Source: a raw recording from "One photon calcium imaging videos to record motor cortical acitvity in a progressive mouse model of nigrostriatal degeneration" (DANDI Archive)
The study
The authors use MitoPark mice, which gradually lose nigrostriatal dopamine neurons, and control mice. They record primary motor cortex (M1) repeatedly at several ages during a reach-to-grasp task, to ask how cortical activity and skilled movement relate to declining striatal dopamine.

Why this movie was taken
It is one of many recordings in that collection, here a control (non-parkinsonian) mouse, ncb1847, at the 20-week age point, freely moving. Virally delivered CaMKII-GCaMP6f (brighter when calcium rises as a neuron fires) labels excitatory neurons, listed as layer 5 intratelencephalic cells. M1 is seen from the side through a prism GRIN lens with a head-mounted one-photon microscope at 20 Hz. Left: fluorescence with out-of-focus glow; any blood vessels look dark. Right: the same field as local dF/F minus its 25 px blur (field-wide changes removed), zeroed at each pixel's 25th percentile, -0.2% black to +3.0% white; active neurons are bright spots, but vessel edges can show with motion or width changes. Excerpt of about 59 s from a longer recording; 7 raw frames averaged per frame (about 0.35 s). No motion or bleaching correction applied here. Reach times and scale not given; the picture may be rotated or mirrored. The excerpt was not chosen for its content.

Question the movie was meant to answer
Which places in the M1 field change in calcium signal during the session, when, and how often?

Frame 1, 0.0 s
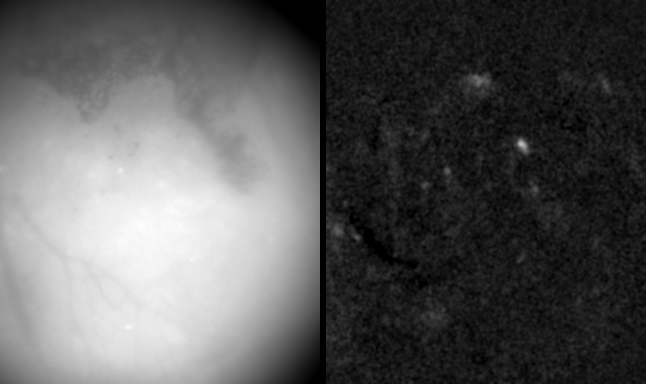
Excitatory neurons in the primary motor cortex of a control mouse are being followed as it moves freely. They are listed as layer 5 intratelencephalic cells, which in general project to other cortical areas and to the striatum, where dopamine shapes how their input influences movement. Here the nigrostriatal dopamine supply should be intact, so this recording gives a baseline for the MitoPark mice. When one of these neurons fires a burst, calcium enters through voltage-gated channels and GCaMP6f brightens, then fades over several hundred milliseconds, so each frame pools roughly one short burst.

At this moment activity is sparse. One compact source is clearly above its own baseline, most likely a single firing neuron, although the raw image shows only diffuse glow there. A broader, softer patch nearer the irregular dark tissue edge is probably a deeper, out-of-focus cell or overlapping processes, and a few fainter spots are weakly active at most. Most of the labelled population is quiet or below detection.

A branching vessel crosses the tissue, absorbing light. One stretch is darker than its baseline, which suggests that it is wider or slightly displaced now, rather than that neurons there are inhibited. A single frame cannot separate these, nor link the activity to a reach.

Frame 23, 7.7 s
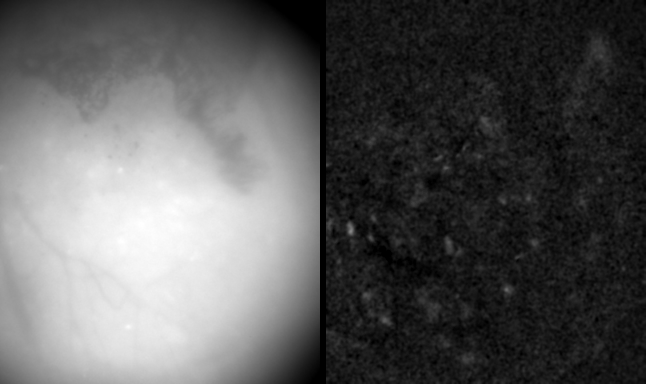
Excitatory neurons in M1 take turns: over these eight seconds activity passes among small, changing sets of cells instead of rising across the labelled population. The neuron that was firing at the start is re-excited near 1.8 s, dims to near baseline by about 4 s, flares again in the same place near 5 s, and is quiet now. This return supports a single cell firing in separate bursts, with calcium pumped out between them. The busiest moment is near 1.4 s, when eight or nine sources are active together, including a neighbour of that neuron, while the broad patch by the dark tissue edge peaks near 1 s and then fades over several seconds, which suits pooled out-of-focus cells or processes.

By now weak activity has moved to other cells, mostly around and beyond the vessel; one of these was brighter a second earlier and is decaying.

From 1.8 to 3.1 s vessel borders and fine texture sharpen together, so the brain probably shifted as the mouse moved, and faint spots then are unreliable. One neuron far above the vessel is an exception: it starts to brighten before the shift and fades smoothly after the tissue has returned, as real calcium would. The vessel's darkening lasts for seconds and is slightly weaker now, which suits a slow change in calibre or position.

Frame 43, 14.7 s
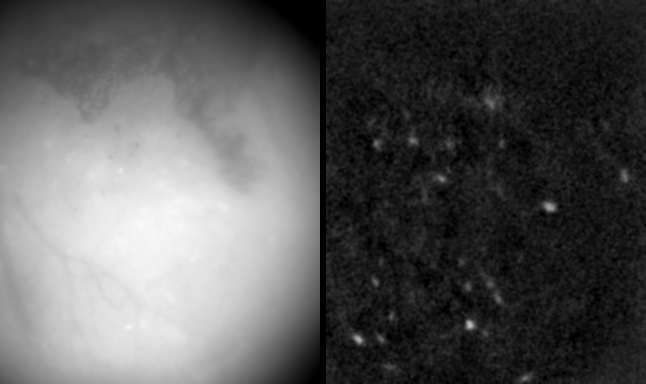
M1 goes from near silence to a broad gathering of activity, as separate excitatory neurons join one after another. Almost none stand out at 8.7 s. Two cells above the vessel then fire in alternation. The one nearer the dark tissue bursts first, at 9.4 s, with a thin process, probably a dendrite, running toward the dark edge; it is already decaying when the other, far above the vessel, peaks at 10.1 s. The first bursts again near 12 s, and the second site brightens again at 13.6 s, though its centre is then slightly offset, so a very close neighbour may contribute.

From 13.6 s several cells below the vessel join in, and by 14.7 s a dozen or more scattered neurons are above baseline. The two brightest also show as new points in the raw image, and the tissue is in place then, so motion cannot explain them. Shared input, perhaps around a movement, could recruit such a set, but behaviour is not shown.

The brain jolts for a single frame at 11.5 s, and tissue-edge texture appears at 13.6 s. The vessel's darkness does not follow these movements: its contrast against the tissue falls slowly, from about 1.1% at the start to 0.85% now, so a gradual change in width or blood absorption is the better reading.

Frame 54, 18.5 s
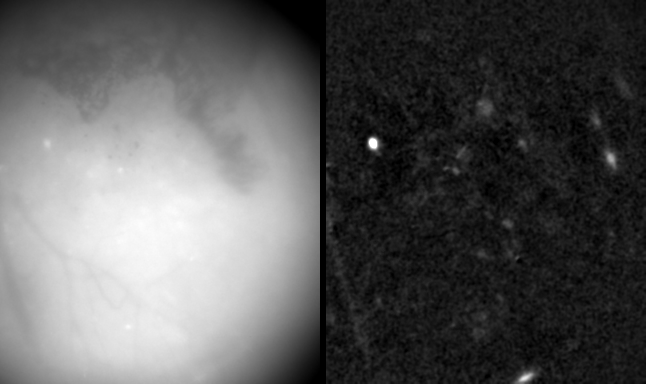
The broad recruitment was brief: most of its neurons fall toward baseline by 15.4 s, and activity then concentrates in a few cells. The neuron far above the vessel, between it and the dark tissue edge, is the same cell that fired near 10 s. It starts to brighten at 15.7 s, hits the display ceiling by 16.8 s, and its underlying signal climbs to about 6% at 17.8 s before turning down. Two seconds of continuous rise needs repeated spikes, because GCaMP6f would already be fading after one short burst.

From 16.1 to 17.8 s a thin process extends from its soma toward the vessel, clearest at 17.1 to 17.5 s. It is probably a dendrite, with calcium entering as spikes back-propagate. It is barely detectable from 18.2 s, with little tissue shift, while the soma still holds over 80% of its peak. In layer 5 of visual cortex dendritic calcium events also rise and decay faster than somatic ones (PMC6974354), so quick clearance is likely, although a focus change remains possible.

A second cell with a short process peaks at 16.8 s and fades, while a separate broad patch, closer to the vessel than the earlier one, peaks near 17.8 s. Two edge sources stay active, so these cells keep separate time courses. A faint vessel edge at 18.5 s again suggests movement.

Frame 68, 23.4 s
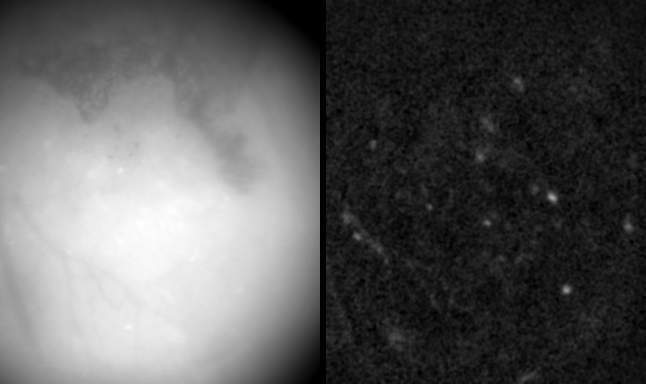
M1 passes from one dominant neuron through a quiet spell into a second, short recruitment. The neuron far above the vessel keeps the display saturated until about 19.6 s, but its underlying signal has been falling since 17.8 s and is barely above baseline now. It takes about 2 s to halve, roughly twice as long as after isolated bursts elsewhere in this field, so its firing probably tapered off rather than stopping abruptly, although slow clearance of a large calcium load could contribute. The two edge sources fade too, and by 21.0 s little else is active.

One cell beyond the vessel then rises to a peak near 22.0 s, and by 22.7 s about ten scattered neurons have joined it. Of two adjacent cells, one is active first and dims as its neighbour brightens, so they fire separately. Some are already lost at 23.4 s, which suits brief shared drive with differing durations, or a chance overlap of separate bursts.

Vessel borders sharpen at 19.2 s, indicating movement, but the tissue is in place now. The faint bright line along the vessel is therefore not displacement: the vessel has lost about half of its initial darkness, gradually, which suits narrowing or reduced blood absorption.

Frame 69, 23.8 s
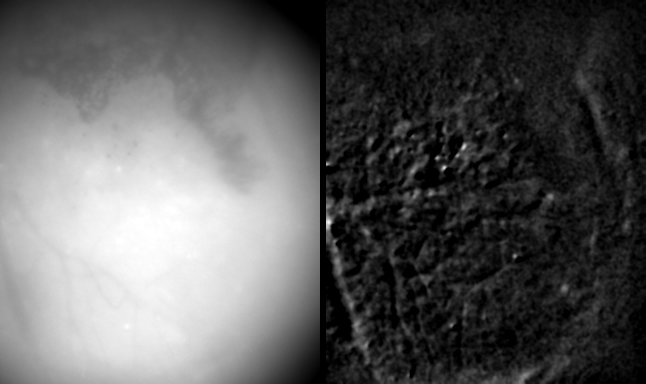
The brain shifts abruptly against the lens, probably because the mouse moved, and this hides what the neurons are doing. Within one frame (about 0.35 s), the vessel and its branches gain paired bright and dark borders, and fine tissue texture sharpens across much of the field. Persistent bright points in the raw image step a short way in the same direction. Many new spots are therefore stationary structures carried off their baseline position, including the brightest near the small dark specks, and do not show firing.

Two neurons beyond the vessel, both clearly active at 23.4 s, remain as fainter spots. Their calcium may be falling as the second recruitment ends, but blur or a focus change could dim them too, and weaker cells cannot be followed.

The line along the vessel is masked by these borders, but the vessel's own contrast barely changes once the shift is allowed for, so the line seen just before was not made by displacement. The irregular dark tissue border moves only about a fifth as far as the tissue below it, perhaps because it adheres to the prism.

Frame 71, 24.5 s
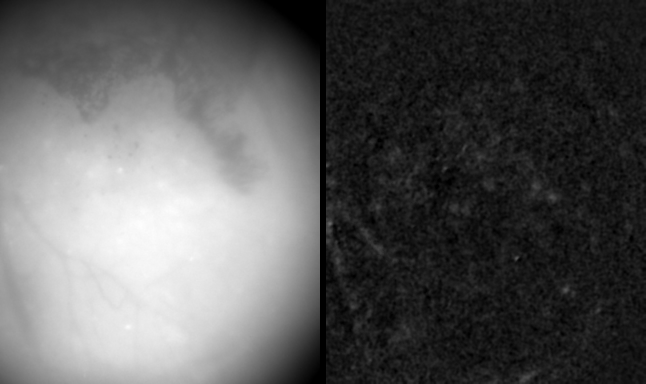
The brain settles back against the lens within about 0.7 s, and M1 beneath it proves to be almost quiet. Most paired vessel borders and fine texture are gone by 24.1 s and nearly absent now. This fast, field-wide recovery supports a brief elastic shift, probably from a movement of the mouse. Small bright-dark pairs persist at a few fixed points, so a slight offset remains.

The two neurons beyond the vessel are still weakly above baseline with the tissue back in place. Their fading since 23.4 s is therefore probably real calcium clearance as the second recruitment ends. Beside one of them a faint neighbour is now visible, and two soft adjacent spots above the vessel are clearest at 24.1 s and then weaken. These may be weakly firing cells, but they are near the noise and their onset could have been hidden by the shift.

A line along the vessel is visible again after the displacement has gone, so the vessel itself is less dark than at the start of the recording, through narrowing, reduced blood absorption or a local focus change.

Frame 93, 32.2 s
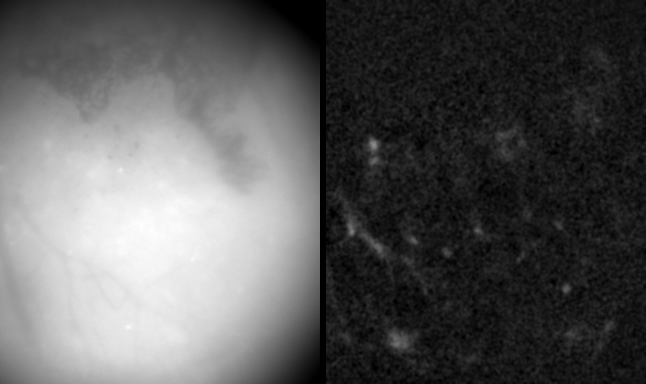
M1 stays in sparse, turn-taking activity for these eight seconds, with no recruitment as broad as that near 14.7 s. One neuron beyond the vessel, faint at 24.5 s, is strongly active by 26.9 s, dims by 29.7 s, brightens again at 30.8 s and is fading now. This suggests separate bursts with calcium clearance between them. The source beside the dark tissue edge that recurs from 25.5 to 31 s is the neuron that was firing at 0.0 s, so this cell keeps returning in small, frequent bursts; only a broad, soft patch remains in that area now. A tight cluster above the vessel is clearest at 26.9 s, and a neuron near the vessel peaks at 30.8 s, leaving a faint remnant.

Two adjacent spots above the vessel are now active. The stronger, also visible in the raw image, is the neuron that dominated from 16 to 20 s, firing again since 31.1 s. A soft patch below the vessel has grown, probably out-of-focus cells or processes.

The main vessel keeps losing darkness, now to about a third of its initial contrast, with little paired bordering. The change is gradual and neighbouring texture stays equally sharp, which favours narrowing or reduced blood absorption over a field-wide focus shift.

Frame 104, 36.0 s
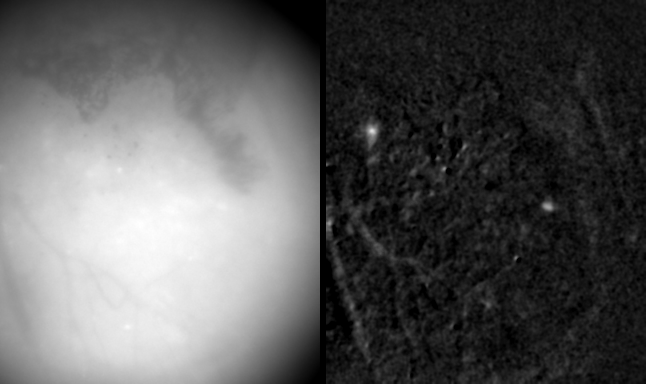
M1 goes from scattered weak firing to near silence, and then two separate neurons fire strongly while the brain is moving. The adjacent pair above the vessel is nearly gone by 32.9 s, and small sets of cells toward the dark tissue edge take over until 33.6 s. By 34.6 s, with the tissue almost back in place, only a few weak sources remain, so this quiet is probably real. The soft patch below the vessel fades over several seconds, as pooled out-of-focus activity might.

The tissue shifts at 34.3 s, largely recovers, then shifts again from 35.3 s, giving the vessels, dark specks and a fixed bright point paired borders. The two bright sources now lack comparable dark partners, which favours calcium entry. The one above the vessel lies farther from the earlier pair than this shift could carry it, so it is probably a neighbouring cell. Their onset during movement hints at motor-related firing, but behaviour is unseen.

The main vessel stays bright even at 34.6 s, further supporting narrowing or reduced blood absorption.

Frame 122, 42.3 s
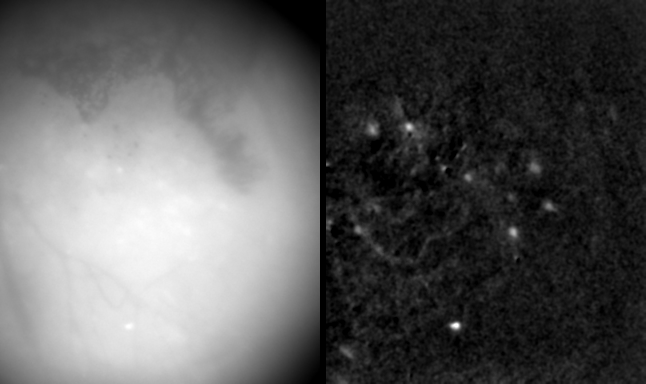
M1 passes from a few neurons firing in turn, through about four seconds of sustained brain displacement, to a third, modest recruitment. At 37.1 s the tissue is back in place and two adjacent spots above the vessel are resolved. The lower now outshines the upper, so these are probably neighbouring cells firing separately. The neuron nearer the dark tissue that was bright at 36.0 s is weak then, strong at 38.1 s, dim at 40.2 s despite a large shift, and active again now. Because its brightness does not follow displacement, it is probably firing in repeated bursts.

The displacement starts near 37.8 s and lasts to 42.0 s, far longer than earlier jolts, suggesting prolonged movement or posture change. Other cells flare in turn at 39.2, 40.2 and 41.3 s. As the tissue settles, eight or more sources stand out; some may have begun unseen during the shift. The brightest sits at a persistent bright point that has brightened and broadened in the raw image. It was already rising from 36.8 s, before the shift, favouring real calcium entry there, whereas a dark dot beside one source above the vessel leaves it less certain.

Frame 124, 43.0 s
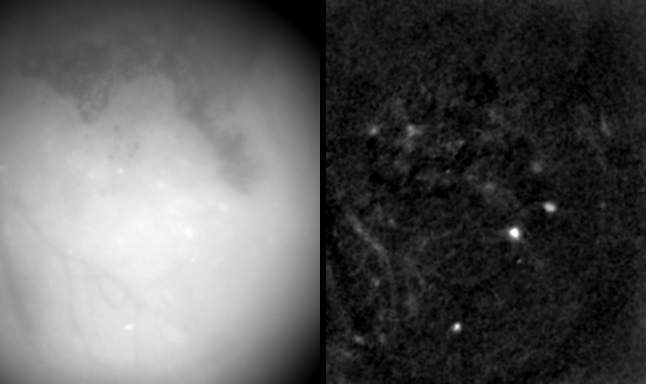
The third recruitment narrows within 0.7 s to a few neurons, two of which are still gaining calcium. A neuron between the far end of the vessel and the tip of the dark tissue goes from moderate to display-saturating by 42.7 s, and another several cell widths away, nearer that tip, rises more slowly. Both also stand out more in the raw image, and neither has a comparable dark partner, so renewed or continued firing is the likely cause. The first was weakly active during the displacement, from about 41 s. It is a different cell from the one that dominated from 16 to 19 s, which lies far from it and is at baseline now; the second is the repeatedly bursting neuron of the past seconds.

Most other cells decline on their own schedules: a small source above the vessel is nearly lost by 42.7 s, while the pair farther above it fades mainly by 43.0 s. One of that pair was still bright at 42.7 s after its dark dot had largely gone, making real activity there more likely than I allowed. The bright cell beyond the vessel has lost about a third of its signal.

The vessel's bright outline changes path within one frame as the tissue settles, then persists along the main trunk, where the slow loss of darkness continues.

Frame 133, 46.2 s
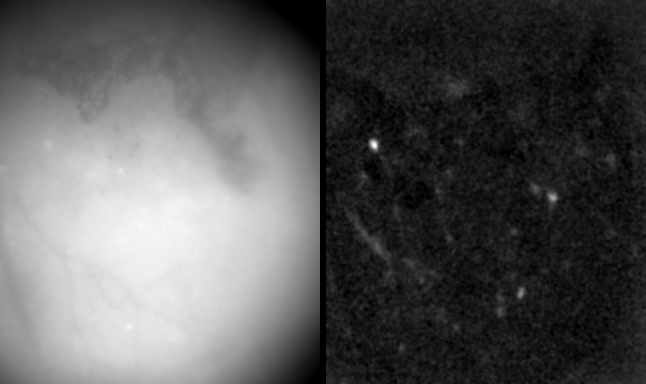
The third recruitment ends, and firing passes to other M1 neurons within about three seconds. The dominant neuron between the vessel's far end and the dark tissue is still strong at 43.4 s, clearly dimmer by 44.1 s and almost at baseline now. Its signal halves in about 1 s, as after isolated bursts of other cells here, so its firing probably stopped abruptly. The neuron nearer the dark tissue and the bright cell beyond the vessel fade alongside it; the latter's persistent point in the raw image is therefore baseline fluorescence.

By 44.8 s a source farther along the dark edge and another below the dominant cell are active; the first is largely gone now, the second persists. Of two adjacent cells near the dark edge, one leads and dims as the other brightens, the order also seen around 22 to 23 s.

The tissue shifts slightly at 45.1–45.5 s. As it settles, the neuron far above the vessel that dominated from 16 to 20 s becomes bright within 0.7 s and appears in the raw image. The dark patch beside it was there earlier, so it is not simply a displacement partner, favouring a real burst.

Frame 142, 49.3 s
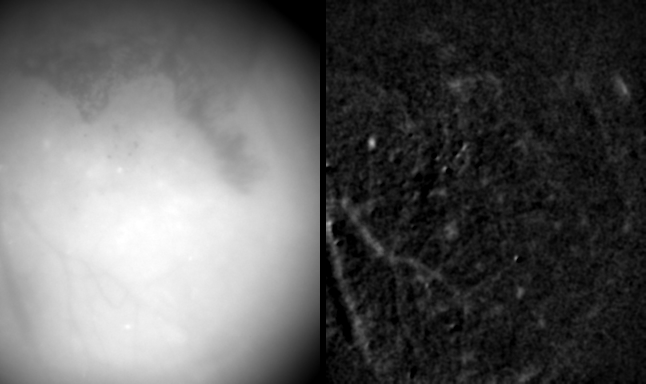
M1 returns to sparse firing, with a few neurons holding calcium for seconds while others take over briefly. The neuron far above the vessel stays strong until 47.6 s, then dims but is still visible now. That outlasts a single GCaMP6f transient, so it probably fired repeatedly; the dark patch beside it is gone by 47.2 s while the cell stays bright, further supporting real activity. The neuron near the dark tissue edge fades by 47.6 s. Two adjacent cells beyond the vessel trade prominence, the second leading near 47.6 s and the first recovering by 49.0 s.

By 48.3 s a soft source above the vessel and an elongated one near the field margin appear. The first is probably a slightly defocused cell; the second could be a dendrite or a soma distorted by the lens edge.

The brain shifts from 49.0 s, giving a second vessel and the dark specks paired borders, so the current dimming is uncertain. The main vessel was bright beforehand, still consistent with narrowing or reduced blood absorption.

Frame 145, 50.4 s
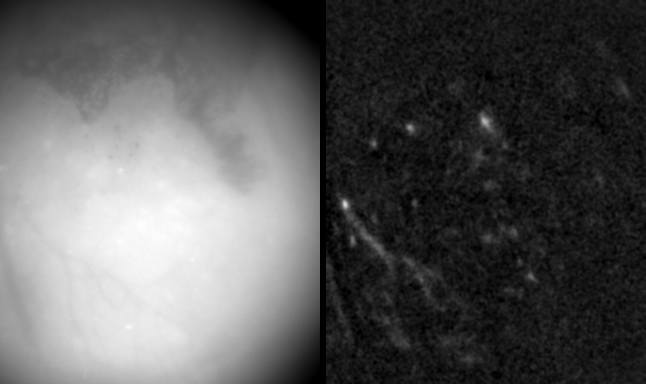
As the brain settles, M1 replaces its fading cells with a small new set that starts within about 0.7 s. A neuron near the earlier bright cell far above the vessel is faint at 49.7 s, peaks at 50.0 s and is already dimming. Another, beside the dark tissue edge, appears at 50.0 s and stays strong; its short tail could be a proximal dendrite or an overlapping cell. A source beyond the vessel peaks at 50.0 s and decays, while two weak neighbours stand out only now. These staggered courses favour separate bursts, although movement could have hidden some onsets.

The earlier bright cell keeps dimming as displacement recedes, so calcium clearance is the likely cause.

A compact spot at the vessel's upper end grows from 49.7 s and persists. It is probably a soma lying over the vessel, but a local vessel change is possible. The trunk stays bright after the paired borders fade, favouring narrowing, reduced blood absorption or altered focus over simple displacement.

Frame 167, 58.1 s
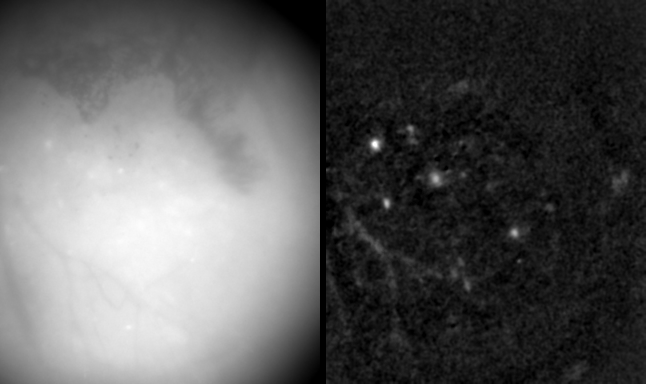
M1 enters a sustained busy spell: from about 53 s, seven to thirteen sources are above baseline at once, though cells still start and stop separately. The cell that appeared beside the dark tissue edge at 50.0 s is gone by 51.8 s. The neuron that saturated the display near 43 s flares at 51.4 s with a weaker immediate neighbour, and both flare again at 56.7 s; only the stronger persists now. A neuron nearer the dark tissue fires strongly at 52.5 s.

By 54.2 s two neurons reach the display ceiling. One, which fired twice between 9 and 12 s, fades within about 1.5 s. The other, far above the vessel, is the neuron that dominated from 16 to 20 s; it peaks near 5% at 54.6 s and is still strong at 58.1 s, with a slight second rise, suggesting repeated firing. A thin process runs from its soma toward the vessel from 53.2 to 54.9 s, along the path seen at 16–18 s, then is lost while the soma stays bright. The same dendrite therefore probably clears its calcium faster than the soma on both occasions.

The spot at the vessel's upper end disappears by 51.8 s while the trunk stays bright, favouring a soma over a vessel change. A soft central source, already faint at 56.7 s, brightens now, although mottling around the nearby specks indicates slight displacement.

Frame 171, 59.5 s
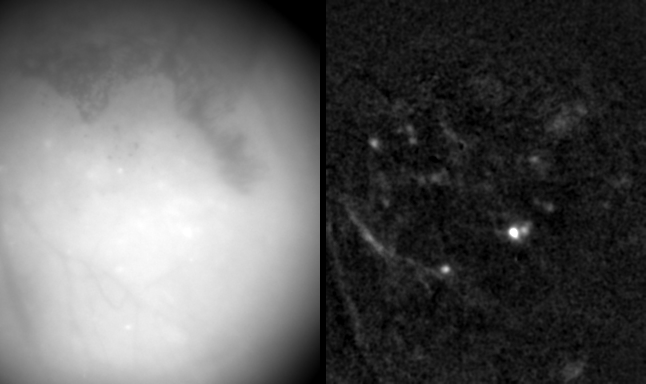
Firing in M1 passes to another dominant neuron within about a second. The cell between the vessel's far end and the dark tissue is modest at 58.4 s, brightens by 58.8 s and saturates the display from 59.1 s, while its immediate neighbour rises more weakly beside it. Both stand out in the raw image. They are the pair that flared at 51.4 and 56.7 s. The stronger cell also fired near 43 s, but without this neighbour, and the neighbour brightened weakly without it near 12 and 36 s. They are therefore separate cells that sometimes fire together, perhaps through shared input, and the weaker signal is not simply glow from the stronger.

The long-active neuron far above the vessel dims step by step, as expected when firing stops and calcium is cleared. A smaller source below it and the soft central one fade too, although a slight shift around 59.1 s may exaggerate their drop.

At the end of the bright vessel line, a source first seen at 58.4 s sharpens into a compact spot at 59.5 s, also visible in the raw image. This is probably a soma in a second burst, but refocusing could contribute. A broad patch by the dark edge grows softly, suggesting out-of-focus activity.

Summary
Excitatory neurons in this control mouse's M1, listed as layer 5 intratelencephalic cells, fire sparsely and mostly in turn. Spikes open voltage-gated calcium channels and GCaMP6f brightens; when firing stops, calcium is cleared and the signal usually halves in about 1 s.

Small, changing sets of cells are active for most of the minute. Activity broadens near 1.4, 14.7, 22.8 and 42.3 s and stays broad from about 53 s. If each cell's trace is shifted in time independently, similar peaks often arise by chance; only the one at 22.8 s reaches the edge of what chance gives. Shared input is therefore possible but not shown. One neuron, far above the vessel and between it and the dark tissue edge, dominates three times (16–20, 46–48 and 53–58 s), through repeated firing. Near silence falls around 8.4, 24.5 and 34 s.

The brain shifts at 1.8–3.1, 11.5, 23.8, 35.3–36, 37.8–42 and 49 s, probably as the mouse moves. Behaviour is unseen and dopamine was not measured.

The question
The movie answers it partly. Where and when are clear for bright cells. The neuron far above the vessel fires near 1.8 and 10 s, from 16 to 22 s, near 31 s, from 46 to 50 s and from 53 s to the end; flares there near 13.6 and 37 s may belong to a very close neighbour. The neuron bright at 0.0 s recurs most often, in about a dozen small bursts, with pauses at 11–16 and 35–45 s. A different neuron, between the vessel's far end and the dark tissue, fires only from 41 s: near 43, 51, 57 and 59 s. Cells beyond the vessel fire two or three times each, one near 22, 27 and 31 s, and one nearer the dark tissue near 23 and 46 s.

Exact counts are not possible: motion hides onsets (37.8–42 s), neighbouring cells overlap, and weak or out-of-focus cells go undetected.

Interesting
1. The neuron between the vessel's far end and the dark tissue brightens with its immediate neighbour near 51, 57 and 59 s, but alone near 43 s, while the neighbour brightens weakly alone near 12 and 36 s. They are probably separate cells. Confidence in that is moderate, in functional coupling low. Source separation over the full recording, tested against time-shuffled traces, would help.

2. The neuron far above the vessel shows a thin process toward the vessel along the same path at 16.1–17.8 and 53.2–54.9 s; both times it vanishes within about 1 s of the somatic peak while the soma stays bright. Layer 5 dendrites in visual cortex also have faster calcium kinetics than somata (PMC6974354); weaker spike invasion as firing slows would also fit. Confidence is moderate to high for a dendrite, low to moderate for the mechanism. Two-photon imaging of both compartments would test this.

3. The main vessel loses its darkness gradually, from about 1.0% below nearby tissue early on to about 0.25% late, independent of the shifts, while other vessels and texture stay largely unchanged. Narrowing or reduced blood absorption is more likely than field-wide focus drift, though local focus could change. Confidence in a vascular change is moderate; a plasma dye or calcium-independent reference channel would distinguish these.

